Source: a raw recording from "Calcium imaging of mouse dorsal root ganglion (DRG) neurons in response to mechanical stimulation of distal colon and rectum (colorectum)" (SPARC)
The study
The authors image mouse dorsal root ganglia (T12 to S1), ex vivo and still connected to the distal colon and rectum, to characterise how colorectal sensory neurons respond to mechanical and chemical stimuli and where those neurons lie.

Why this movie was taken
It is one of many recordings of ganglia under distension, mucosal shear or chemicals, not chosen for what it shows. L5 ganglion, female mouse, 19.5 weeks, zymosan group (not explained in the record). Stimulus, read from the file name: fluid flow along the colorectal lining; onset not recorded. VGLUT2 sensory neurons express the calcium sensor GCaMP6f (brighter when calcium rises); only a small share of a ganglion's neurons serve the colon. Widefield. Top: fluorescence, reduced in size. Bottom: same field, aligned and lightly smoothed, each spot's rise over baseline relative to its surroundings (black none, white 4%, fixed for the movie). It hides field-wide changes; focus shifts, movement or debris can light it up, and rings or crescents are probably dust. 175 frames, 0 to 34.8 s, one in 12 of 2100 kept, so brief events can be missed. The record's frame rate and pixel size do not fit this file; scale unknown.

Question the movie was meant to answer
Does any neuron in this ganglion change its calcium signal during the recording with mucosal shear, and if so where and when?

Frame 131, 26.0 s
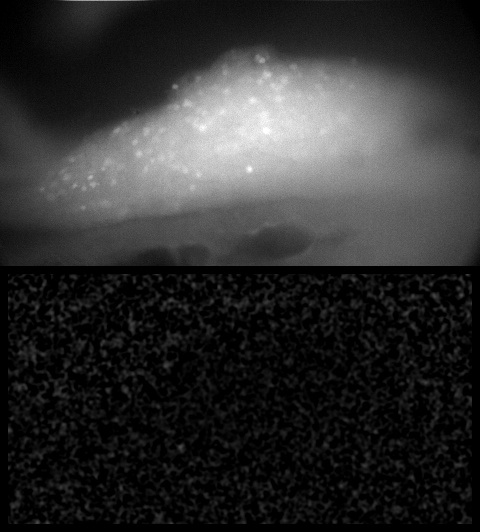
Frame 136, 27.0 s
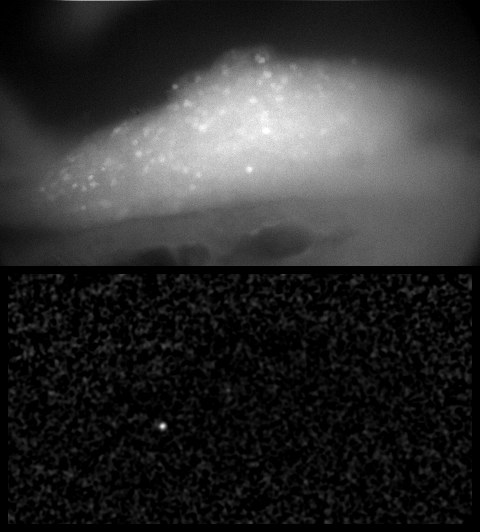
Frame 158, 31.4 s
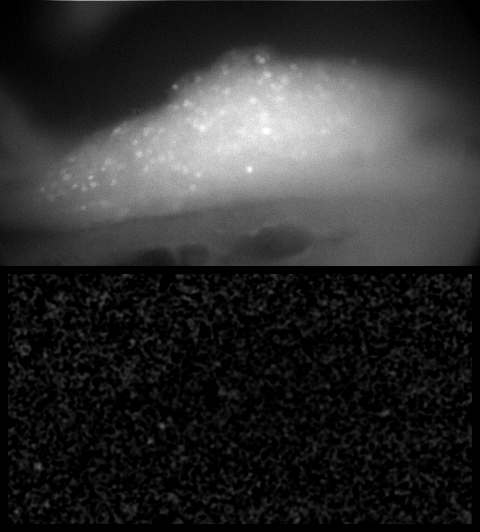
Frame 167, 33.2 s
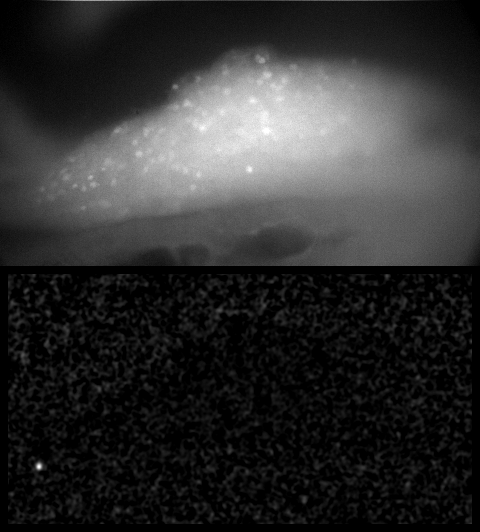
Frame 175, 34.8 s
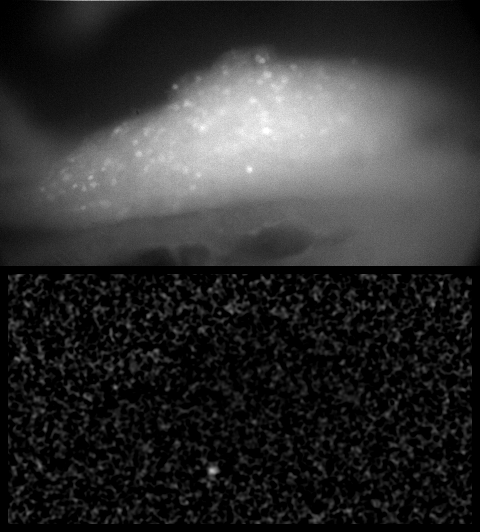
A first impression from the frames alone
One neuron gives at least three calcium rises of growing size, with longer gaps between them. Seen: a faint rise at 27.2 to 27.6 s, a clear one peaking near 29.0 s and almost gone by 30.6 s, then the strongest from 31.8 to 33.2 s, all in one fixed, cell-sized spot. The map saturates during the last rise, so growth is a minimum estimate. Known: an afferent under steady mechanical drive usually adapts, so its responses shrink. Inference: growth could mean increasing flow or pressure, sensitisation of the ending (the mouse is in the zymosan group), or intrinsic bursting in which more spikes invade the soma each time. The first rise begins within about a second of the first responder's onset, so a shared trigger is possible.

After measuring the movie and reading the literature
One gut-linked ganglion neuron is active late
One nerve cell in a ganglion still connected to the mouse colon becomes active in the last eight seconds of one of four recordings, with a small rise, a larger one and a slightly larger, longer one; only the last two are securely separate, and the growth fits more or longer firing adding up in the calcium signal.

First, what counts against any strong claim: this is one cell, active in 1 of 4 recordings of its ganglion and silent in the only repeat shear trial, though focus differed slightly there. No spike, pressure or flow record exists.

What is seen is a real cellular signal. A neuron at the tapered tip, almost invisible at rest, brightens in one fixed cell-sized spot. The unsaturated upper panel gives 3-frame peaks of 2.2% at 27.4 s, 5.2% at 28.8 s and 6.6% at about 33.0 s, with 4.6% at 34.4 s. None of 300 brightness-matched positions reaches these levels. Neighbours are flat, motion is at most about 0.3 pixel and focus is stable.

The listed pattern is only partly secure. The second and third rises are clearly separate, and the third is higher by 1.4-1.7%, a margin reached at 1 or 2 of 300 null positions, although one unweighted trace gave nearly equal maxima. The dip between the first two rises is within noise (25 or 93 of 300 nulls). A final, smaller re-rise is also uncertain (39 or 5 of 300), so it cannot be used to overturn the trend, as I first argued. 'Longer gaps' rests on two gaps at most and is undecided. Keeping one frame in 12 could hide dips and spikes but cannot create rises lasting seconds.

The interpretation fails for lack of its premise. Steady mechanical drive is not shown: displacement suggests flow on near 5.3 s in 3 of 4 shear movies, but flow off near 27 s is clear in only 2 of 4 and weak in this one. An offset response is possible but poorly supported: 2 of 10 responding regions in the shear movies start within 1 s of 27 s, both in this movie, and none of five in the T13 movie with the clearest late step. Sensitisation by zymosan cannot be tested without vehicle-group responders.

The best explanation is ordinary: sparse spikes whose calcium sums. The laboratory's paper (PMC7991386), the nearest work I opened, reports single-spike transients of about 1.3 s, a climbing baseline above 0.5 Hz and shear firing usually below 2 Hz, and warns that large GCaMP6f magnitudes do not measure sensitisation. Against simple carry-over, deconvolved drive grew across the first three rises (3.0, 8.2, 14.6; then 3.7), so this cell probably fired more in the later rises; why is untested. Left as new is one increasing sequence in one cell, which three events would give by chance one time in six.

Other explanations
1. Zymosan sensitisation: about 3%. Test needed: vehicle-group responders; not available (the one saline shear movie opened has none above the 110 threshold). Against: silent in the second shear trial.
2. Rising flow or pressure: about 5%. Test needed: flow log; not recorded. No matching displacement ramp is evident.
3. Discharge triggered by flow end, or by gut contraction then: about 10% as trigger. Tested indirectly, and it came out mainly against: at the 110 threshold, excluding the two drifting upper-left patches in the main movie, first onsets within 1 s of 27 s occur in 2 of 10 responding regions over four shear movies, both in the main movie (26.4 and 27.2 s); 0 of 2, 0 of 0 and 0 of 5 in the others, including T13, where the late step is clearest. The 26.4 s onset precedes the main-movie step at 27.6 s. For: the first responder re-rises near 29 s in the second L5 shear trial.
4. Spontaneous or intrinsic bursting: about 45% as trigger. For: no repeat in 3 movies. Against: near-coincidence with the first responder, once.
5. Focus, drift, debris, saturation: under 3%.
6. More spikes invading the soma: cannot be separated from firing rate here.
Triggers 1-4 are compatible with the best explanation and are not exclusive of it; the remainder is unassigned.

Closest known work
Nearest, PMC7991386 (opened): same laboratory, mouse line, preparation and stimulus; transients to shear, baseline climbing with spike rate. What is left as new is only this one cell's increasing sequence, in one trial.
PMC6513768 (opened, passages): 791 colorectal afferents, 0.9% in L5; transients follow single spikes to 4 Hz, at 8 Hz raised magnitude gives a qualitative rate estimate; timing preferred over magnitude. No growing series in the passages read.
PMC3791392 (opened, passages): maintained discharge of calcium transients in rectal afferent endings under stretch. Differs: endings, stretch, paralysed gut.
PMC12140901 (not opened; abstract opening): clustered firing of adjacent DRG neurons triggered by vessel movement after nerve injury. Differs: cells here are far apart, no injury stated.
Hartung and Gold 2020: known only as cited in PMC7991386; not opened.

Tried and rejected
Focus or drift; map saturation as source of the growth; Lyr2 shear as a simultaneous second plane (first responder onset about 17 vs 26.4 s, so treated as a separate trial); motion for the 5.4 s bump (the larger displacement at 8.2 s gives none, but the bump stays unresolved). Withdrawn on re-test: a definite smaller fourth rise, and flow end as a leading trigger. My earlier z scores assumed white noise and are replaced by 300-position nulls. Not possible: spike counting, flow comparison, vehicle comparison. Literature searches on burst growth, afterdischarge and offset responses found no closer match in titles and abstracts; not proof of absence.

